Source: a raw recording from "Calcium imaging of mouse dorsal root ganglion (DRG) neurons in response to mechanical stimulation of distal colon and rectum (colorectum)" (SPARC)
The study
The authors remove the mouse colorectum with its spinal nerves and DRGs still connected, stimulate the colorectum mechanically (distension, mucosal shear) and then chemically, and record which DRG neurons respond and where they lie.

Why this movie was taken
It is one of many recordings, made to survey responses across ganglia from T12 to S1; it was not chosen for its content and may be uneventful. It shows the T12 DRG of one female mouse (14.8 weeks, saline group). According to the file name, the stimulus is fluid flow along the colorectal lining; onset times are not recorded. VGLUT2 sensory neurons express GCaMP6f (brighter when calcium rises). Only a small share of a ganglion's neurons serve the colon. Widefield. Top: fluorescence, reduced in size. Bottom: the same field aligned, showing each spot's rise over baseline relative to its surroundings (black none, white 4%), lightly smoothed; it hides field-wide changes, and focus shifts, movement, debris or dust can light it up. 175 frames, stated as 0 to 34.8 s, one in 12 kept, so brief events can be missed; the record's frame rate and pixel size do not fit this file. Scale unknown.

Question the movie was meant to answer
Does calcium change in any neurons of this ganglion during the recording, and if so where, when and for how long?

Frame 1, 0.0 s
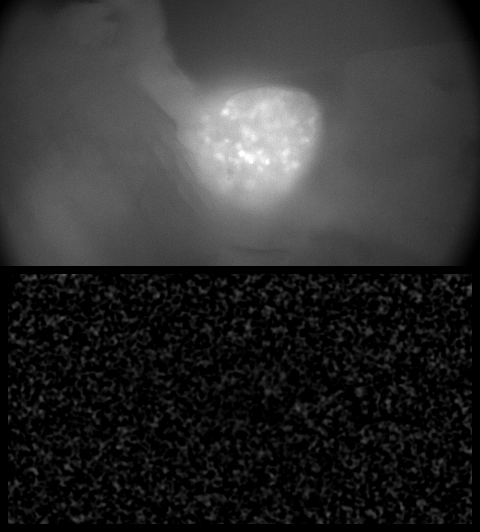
The T12 ganglion holds the cell bodies of sensory neurons, each with one axon that splits into a branch to the periphery and a branch to the spinal cord. A small minority serve the colorectum. In those cells, flow shearing the lining should open mechanically gated channels in the endings. If the endings fire, spikes travel up the axon, and those that invade the soma open voltage-gated calcium channels, so GCaMP6f brightens there within a fraction of a second and fades more slowly as calcium is pumped out. The recording asks whether any soma does this.

At the start the ganglion is a glowing oval with a paler cord, probably its nerve or root, leaving at one end. Packed round spots inside it are VGLUT2 neuron somata, brightest in a cluster near the middle. That brightness alone does not mean firing: it mixes reporter amount, resting calcium and depth, and out-of-focus cells add the haze.

No neuron stands out as active. The rise-over-baseline map shows only faint grain, no stronger over the ganglion than over surrounding tissue where there should be no somata. The neurons therefore appear to be at rest, as is usual for most DRG neurons without stimulation, though whether flow has begun is unknown.

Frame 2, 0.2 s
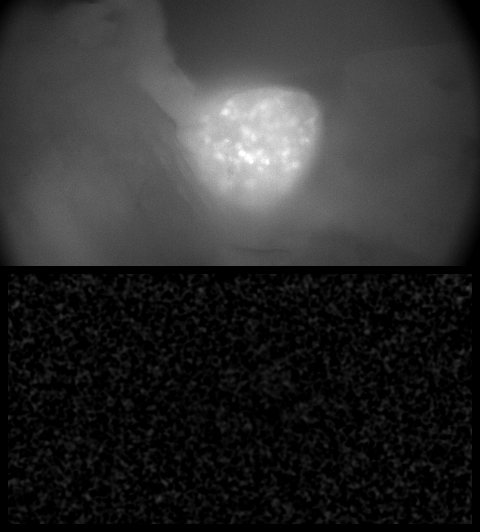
[0.2 s] The neurons of the ganglion stay at rest: no soma gained calcium over this interval. The rise-over-baseline map still holds only faint grain, and its specks have rearranged since the first frame instead of persisting, whereas a firing soma would show a compact, cell-sized spot that outlasts one frame, because GCaMP6f takes some hundreds of milliseconds to fade after a burst of spikes. The same somata remain bright in the raw fluorescence, including the central cluster, which fits a steady difference in reporter amount, resting calcium or depth between cells and gives no sign of new firing.

This says little about shear sensitivity yet. Flow may not have started, the few colon-serving cells may lie out of focus, or one or two spikes may raise somatic calcium too little to show above the haze.

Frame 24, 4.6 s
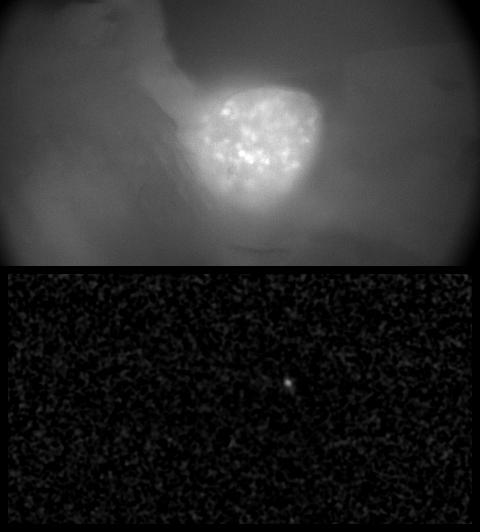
One neuron in the ganglion is firing for the second time, and its soma is gaining calcium because spikes are arriving faster than it can clear their load. The cell lies well inside the ganglion, in the half away from the nerve or root and clear of the bright central cluster. It first rose briefly, reaching a little over 1% above its surroundings at about 0.4 to 1.0 s and fading over the next second. The same compact, soma-sized spot then returns at 3.6 s and climbs to between 2 and 3% by 4.6 s. In lumbosacral ganglia prepared this way a single spike usually adds over 3% and fades within 1 to 2 s (PMC6513768), so haze probably dilutes the rise here. A climb lasting a second still points to several spikes adding up, though the stated times are uncertain.

Its neighbours, including the brightest somata, stay quiet and the ganglion hardly shifts, which argues against movement or a focus change.

Shear of the colorectal lining could be driving this cell, but with the flow onset unknown, spontaneous firing remains possible.

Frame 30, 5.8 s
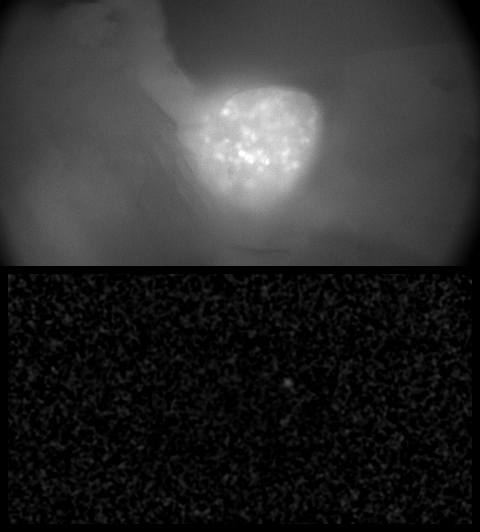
The active neuron has passed its calcium peak and is now clearing the load, probably because its spike train has slowed or stopped. Its GCaMP6f signal stays high from 4.6 s to about 5.2 s, strongest near 5.0 s at about 3% above its surroundings, as if entry through voltage-gated channels roughly matched removal. It then falls steadily to about half the peak by 5.8 s, probably as membrane pumps, exchangers and internal stores take calcium up. A halving within roughly a second suits GCaMP6f in a soma, if the stated times hold.

The smooth rise and fall at one fixed place strengthens the case for a real calcium transient over drifting debris. No other soma joins in, so any drive reaches this cell alone among those visible.

A burst this short could be a rapidly adapting response to flow or a spontaneous discharge. The same cell had already given a smaller discharge about 4 s earlier, so it fires intermittently, but without the flow onset that does not settle the matter.

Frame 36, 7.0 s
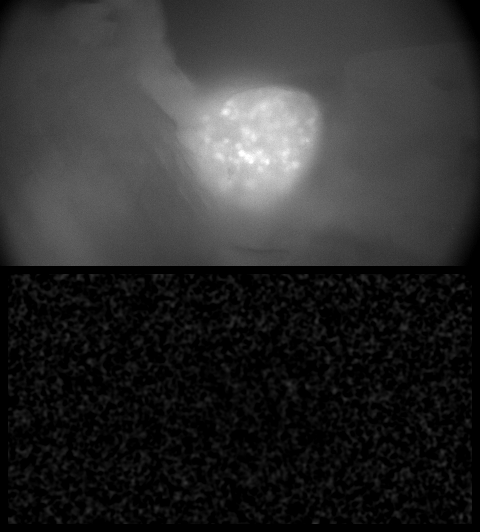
The active neuron has cleared most of its extra calcium but still carries a small remainder, so it has probably stopped firing or dropped to a low rate. Its GCaMP6f spot keeps fading at the same place, to just under 1% above its surroundings by 6.2 s. The decline then flattens, leaving about 0.5% from 6.6 to 7.0 s, more than chance grain would hold at one spot for so long. A fast fall followed by a slow tail could mean that pumps removed most of the load while internal stores gave some back more slowly, or that occasional spikes still arrive. No clear second rise interrupts the way down.

The main part of the transient lasted nearly 3 s by the stated times, from 3.6 s, and recovery is not yet complete. Its fall towards baseline also argues against a lasting focus shift.

No other soma joined in. If flow was still running, this cell's endings may have adapted; if flow had stopped, or never started, the silence says nothing about adaptation.

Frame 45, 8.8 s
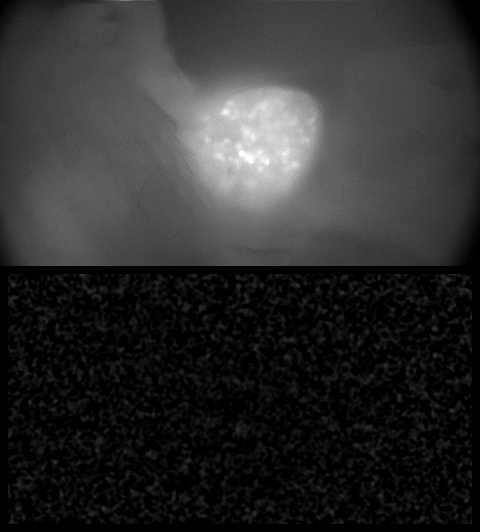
The neuron that fired has now returned to rest, while a second soma may be starting to gain calcium. The first cell's small tail shrinks slowly and is lost in the grain by about 8.6 s, some 3.5 s after its peak, without another clear burst. That full recovery, with no lasting rise, fits a brief discharge in a healthy cell better than damage or calcium overload. Its slow end suggests that the last of the load was removed by something gentler than the first fast fall, or that a few late spikes delayed recovery.

A faint spot at the edge of the bright central cluster begins to rise from the grain at about 8.6 s and is clearer at 8.8 s, at under 1%. With only two samples it is a candidate, and steep brightness edges in the cluster call for caution.

The first cell's silence after one short burst still fits either a rapidly adapting ending or intermittent spontaneous firing.

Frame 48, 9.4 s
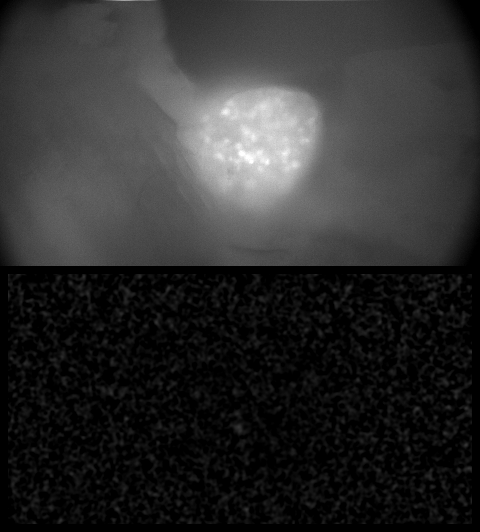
A second soma, at the edge of the bright central cluster, is gaining calcium, probably from a few spikes. The faint spot at 8.8 s has stayed at the same place and grown slightly, to about 1% above its surroundings by 9.4 s, while the surrounding grain rearranges. A slow, continuing rise fits GCaMP6f reporting spikes that arrive before the calcium from earlier ones has been removed.

The rise is well below the first neuron's peak, so I hold it less firmly. A cell partly out of focus would also look this weak, because haze dilutes its signal. The cluster's steep brightness edges make it the likeliest place for a tiny movement or focus change to mimic activity, but the ganglion has hardly shifted and the brightest somata beside this one do not change.

The first neuron stays at baseline, so the two cells are not firing together here. If both serve the colorectum, they would be responding at different times, but shared drive from flow cannot be shown.

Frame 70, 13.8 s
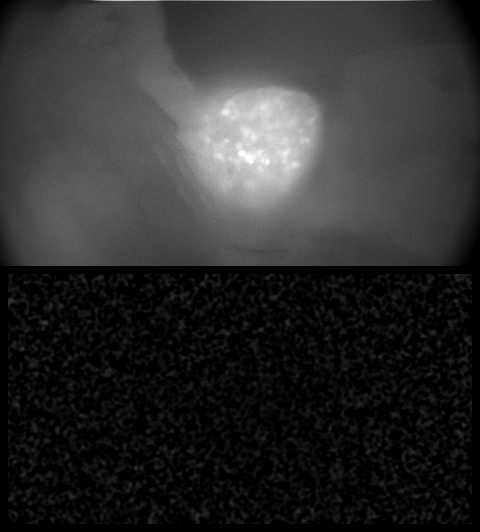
The second soma, at the edge of the bright central cluster, carried a small, sustained calcium load and has now cleared it. Its GCaMP6f spot holds near 1% above its surroundings at the same place through 10.8 s, peaks at about 11.0 s, then declines from 11.2 s and is lost in the grain by about 12.6 s. Counting from 8.6 s, the rise lasted about 4 s. In lumbosacral ganglia prepared this way a single spike's signal fades within 1 to 2 s (PMC6513768), so slow, repeated firing, with each spike topping up calcium as pumps removed it, is the better guess.

Its persistence and single decline make random noise unlikely. A focus change that later reversed remains possible beside such bright cells, but the ganglion shows no matching shift.

By 13.8 s no soma stands out, and the first neuron has not fired detectably again. The two cells were therefore active in turn, which could reflect different thresholds to flow or unrelated spontaneous discharges.

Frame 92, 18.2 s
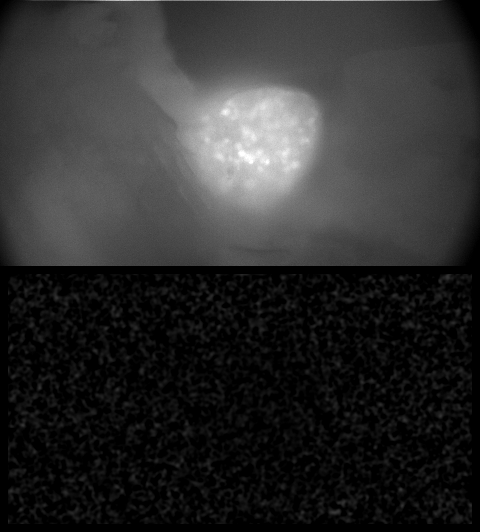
A third soma, near the ganglion margin and well away from the two earlier cells, has given one small, brief discharge, and the ganglion is otherwise at rest. Its compact GCaMP6f spot emerges from the grain at 15.4 to 15.6 s, reaches about 1% above its surroundings at 16.0 s and is gone by about 16.8 s. A rise and fall at one fixed place over more than a second, with no change in its neighbours, fits one spike or a short run of spikes whose calcium was then removed.

Both somata that were active earlier stay at baseline: the first has been silent since its tail ended near 8.6 s and the second for over 5 s. The three cells have so far fired at different times, which fits differing thresholds or adaptation to flow, or occasional spontaneous firing.

The grain is weaker over the bright ganglion than over surrounding tissue, so a rise like the first neuron's should have shown in any focused soma. Deeper cells and a rise shared by the whole ganglion could still be missed.

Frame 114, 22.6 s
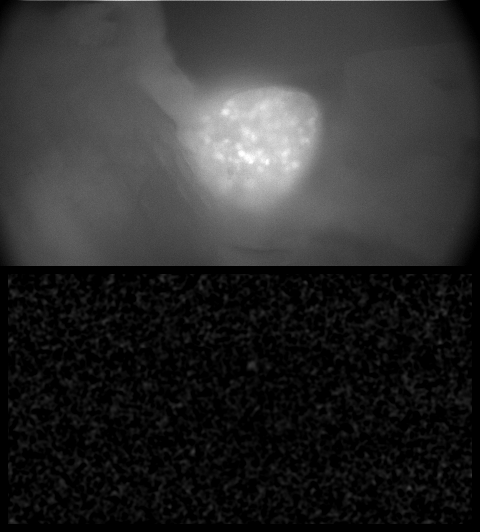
The third soma, near the ganglion margin, is gaining calcium again, in the same cell and place as its small discharge at 16.0 s. Its compact GCaMP6f spot emerges at 22.0 s and stays at about 1% above its surroundings from 22.2 to 22.6 s. One spike, or a few, could account for a rise this small. The return some 6 s after the first discharge shows that this cell fires intermittently, as spontaneous bursting or fluctuating flow could both produce.

A separate, weaker patch brightens at about 19.4 s, holds near half a percent from 20.4 to 21.4 s and fades by about 22 s. It lies on the side of the central cluster away from the nerve, about a third of the ganglion's width from the first neuron, so that neuron has not fired again. The patch is broader and fainter than the other active somata, as a deeper cell would look. It grows slowly and does not return cleanly to its starting level, so a slight focus change could also explain it.

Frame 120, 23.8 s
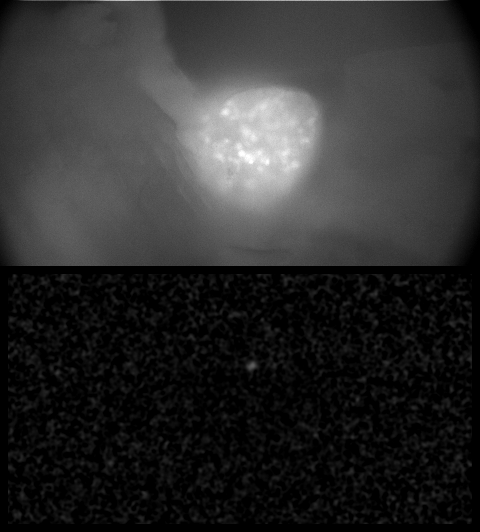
The third soma, near the ganglion margin and well away from the central cluster, has stepped up its firing, and its calcium has risen to about twice the level at 22.6 s. Its GCaMP6f spot stays near 1% or less through 23.0 s, climbs sharply at 23.2 s and is strongest around 23.4 to 23.6 s, a little over 2% above its surroundings. By 23.8 s it is falling but still above 1%. The weak start followed by a steep climb probably means one or a few scattered spikes, then a closer run that brought calcium in through voltage-gated channels more quickly than pumps removed it. The fall suggests that firing is already slowing.

The spot stays compact and fixed while neighbouring somata remain quiet, which argues against movement or a focus shift. The two earlier cells show no clear rise alongside it, so there is no sign of synchronous drive. Staggered responses to flow and independent spontaneous firing both remain possible.

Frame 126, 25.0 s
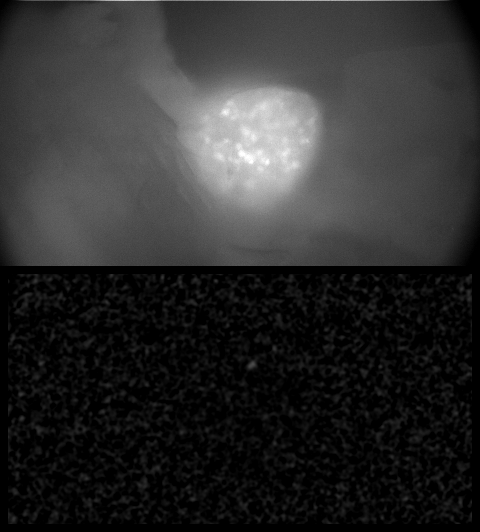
The third soma has fired in two bouts in close succession, probably pausing long enough between them to clear most of its calcium. The fall seen at 23.8 s continues: its GCaMP6f signal weakens through 24.0 and 24.2 s and is down near the grain at 24.4 s. It then returns at the same place, faint at 24.6 s and clear at 24.8 and 25.0 s, at a little over 1%, about 60% of the first bout's peak. Pumps can only lower calcium, so the second rise needs fresh entry, most simply from renewed spikes.

The fall takes well under a second, faster than the first neuron's, perhaps because this cell took in less calcium. A small back-and-forth movement beside the ganglion's bright margin is an unlikely cause, because the ganglion as a whole holds still through both bouts.

No other soma rises convincingly with it. Repeated short bouts could follow fluctuating shear or be intrinsic bursting.

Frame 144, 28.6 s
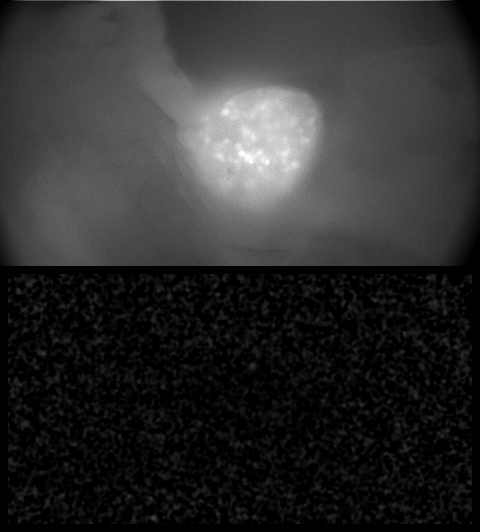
The third soma, near the ganglion margin, has ended its second bout and is now giving faint, isolated discharges. Its GCaMP6f signal, a little over 1% above its surroundings at 25.0 s, is down near the grain by 25.6 s and at baseline by 26.0 s. The cell therefore removed most of its calcium within well under a second, about as fast as after its first bout, which suggests that both bouts were short runs of spikes with small loads. A faint, compact spot then returns at the same place at about 27.4 to 27.8 s, sinks by 28.0 s and comes back at 28.4 to 28.6 s, each time under 1%. Either alone would hardly count, but two in a cell already known to fire make a few new spikes more likely than chance.

The first two somata and the rest of the ganglion show no convincing rise. With this cell stirring again after about 2 s of quiet, its firing is irregular, which fits either intrinsic bursting or fluctuating shear.

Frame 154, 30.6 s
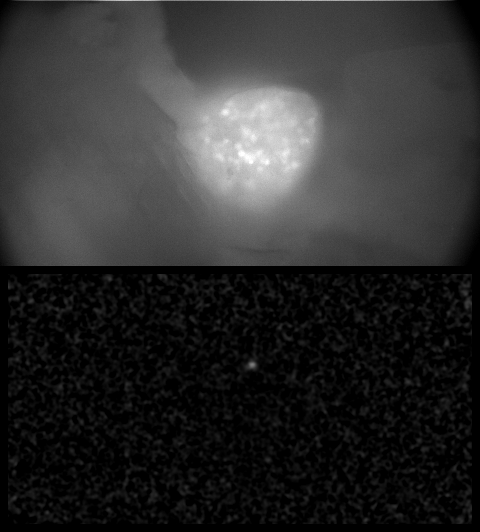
The third soma, near the ganglion margin, has started another burst, this time strong enough to be clear. The faint rise at 28.6 s was not its beginning: that spot was gone by about 29.0 s and the cell stayed quiet through 30.0 s, so it was at most a few isolated spikes. GCaMP6f signal then returns at the same place at 30.2 s and climbs by 30.6 s to roughly 2% above its surroundings, about level with this cell's peak near 23.6 s. So steep a climb suggests a fast run of spikes, bringing calcium in through voltage-gated channels well ahead of removal.

The first two somata and the other neurons show no matching rise, which again argues against movement. The burst comes some 5 s after the second bout and is no weaker, so the cell is not simply adapting to one steady stimulus. Intrinsic bursting or renewed, fluctuating shear fits better, but without the flow onset neither can be chosen.

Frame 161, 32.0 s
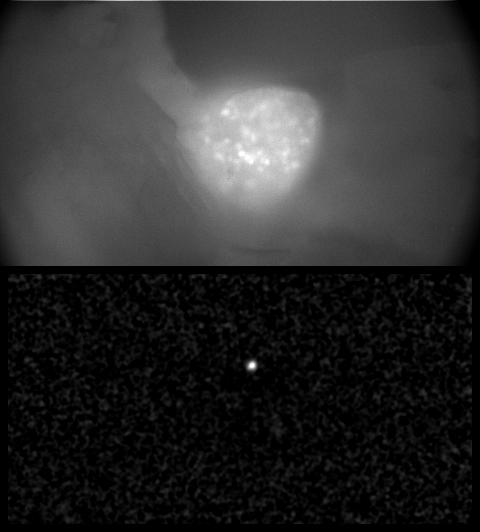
The third soma, near the ganglion margin, is still firing and has reached the largest calcium load of the recording. Its GCaMP6f signal climbs from about 2% above its surroundings at 30.6 s to more than 3% at 31.2 s, dips by 31.6 s, then rises again to about 5% at 32.0 s. Spikes probably slowed briefly and then sped up, each adding calcium before pumps had removed the last load. Unlike its earlier bouts, which faded in under a second, this discharge has lasted nearly 2 s without clearing, so a longer train is likely.

A faint, diffuse patch beside the central cluster, toward the edge away from the nerve, brightens slightly through 31.0 to 32.0 s. It lies where the weak patch appeared at about 20.4 s, but it barely exceeds the grain, so it could be slow firing in a deeper cell or a slight focus change. A small movement alone is now a poor explanation for the third soma's compact, growing rise. Whether flow drives it remains open.

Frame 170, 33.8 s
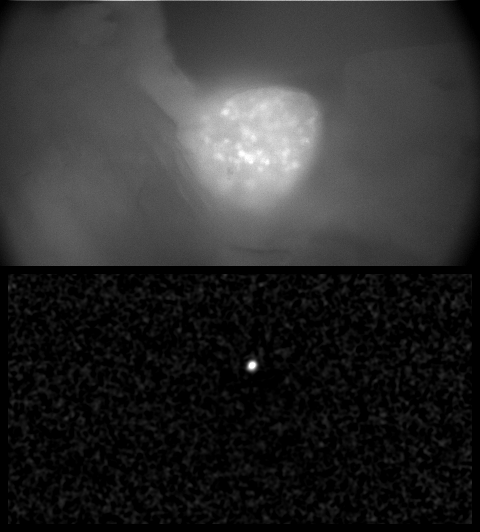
The third soma, near the ganglion margin, is sustaining its discharge, with calcium entry now roughly balancing removal. Its GCaMP6f signal rises a little further, to about 6% above its surroundings by 32.4 s, and then holds near that level through 33.8 s with no steady climb or fall. In lumbosacral ganglia prepared this way, a single spike's signal returns to baseline within 1 to 2 s (PMC6513768), and this cell lost its earlier, smaller loads faster still. A signal held this high therefore most simply means continued spiking. Slower clearance of a heavy load may help, but alone it should let the signal fall.

The burst has now lasted about 3.6 s, already one of the longest rises here, with no sign yet of adaptation. Sustained shear would suit a slowly adapting ending, but intrinsic firing remains possible.

The diffuse patch beside the central cluster has sunk toward the grain, and the first two somata stay quiet, so there is still no sign of a shared response.

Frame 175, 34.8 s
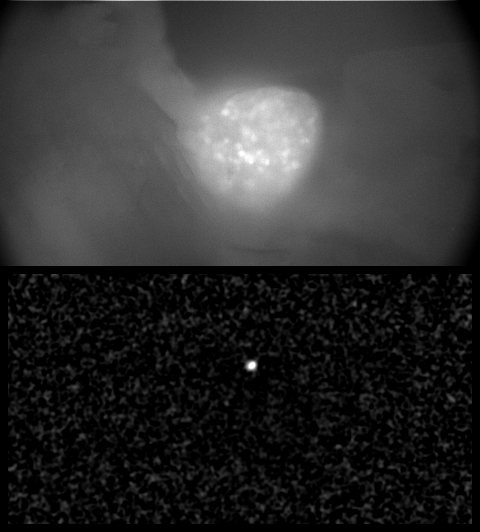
The third soma, near the ganglion margin, still carries a heavy calcium load when the recording ends, so its longest discharge is cut off before recovery can be seen. Its GCaMP6f signal stays near 6% above its surroundings from 33.8 to 34.8 s, with scatter but no steady decline. Entry and removal therefore still appear to be in balance, and spiking has probably continued to the end. The ganglion holds almost still and its other somata do not change with this one, so movement or focus cannot account for it.

No other soma joins in. Calcium therefore rose clearly in two neurons: the first briefly at about 0.4 s and then for about 5 s from 3.6 s, including a slow tail, and the third in several small bouts before this rise of at least 4.6 s. The second, weaker cell is probable, and the diffuse patch beside the cluster is only a candidate. Their staggered timing shows selective activity, but without the flow onset it cannot establish shear sensitivity.

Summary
T12 sensory neurons carry signals from the periphery to the spinal cord. Spikes that invade a soma open voltage-gated calcium channels, GCaMP6f brightens, and pumps, exchangers and stores then remove the calcium. Most visible somata stayed at rest.

By stated times, the first neuron, in the half of the ganglion away from the nerve or root, rose to a little over 1% above its surroundings at about 0.4–1.2 s. It rose again from 3.6 s, peaked near 5.0 s at about 3% and kept a small tail until about 8.6 s. It showed no later repeat. A second soma at the edge of the central cluster probably held about 1% from 8.6 to 12.6 s. A third, near the ganglion margin, rose to about 1% at 15.4–16.8 s, then had bouts at 22.0–24.4 s (just over 2%) and 24.6–25.6 s, and faint rises near 27.6 and 28.6 s. It rose again from 30.2 s and held about 6% from 32.4 s to the end. A weak, broad patch beside the cluster, at about 19.4–22 s, may be a deeper cell or a focus change. Spike trains are the likeliest cause, but spikes were not recorded.

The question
The movie answers this partly. Calcium clearly rose in two neurons: the first twice (0.4 s, and 3.6 to about 8.6 s; frames at 4.6 and 5.8 s), and the third in small bouts from 15.4 s (23.8 and 25.0 s), then from 30.2 s for at least 4.6 s (30.6 to 34.8 s). The second soma (9.4 s) is probable and the patch is only a candidate. Durations are uncertain: earlier work with a similar preparation recorded 100 frames per second (PMC6513768), and at that rate this file would span 21 s. Deep cells, very brief events or ganglion-wide rises could be missed. Without the flow onset, the movie cannot show that shear caused any of this.

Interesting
1. The third neuron may be shear-sensitive. Its small bouts did not grow steadily, but they ended in a sustained rise. In another shear recording of this ganglion a soma at the same place gave a small bout and then a sustained rise, while that place stayed quiet in a third shear recording and showed no clear response in two probable distension recordings. Focal plane may explain some silence, so confidence is moderate. Repeated, time-stamped flow steps in one focal plane, with and without nerve block, would test it; lidocaine on the nerve silenced spontaneous firing in inflamed mice (PMC11017743).

2. The third neuron lost most of its early bouts in under a second, whereas the first fell to about a third in 1 s and then kept a tail for over 2 s. Calcium load, pump capacity, store release or late spikes could explain this. I am only moderately sure, because signals are small and timing is uncertain. Matched evoked spike trains with full-rate imaging, then pump or store inhibitors, would test it.

3. The active somata showed no convincing joint rises, even during the third neuron's largest discharge. This argues weakly against strong spread of excitation between neurons. In inflamed mice, gap-junction coupling in the ganglion increases and blocking it reduces neuronal hyperexcitability (PMC4602093). Confidence is low with so few cells. Driving one soma while imaging its neighbours, with and without gap-junction block, would test it.

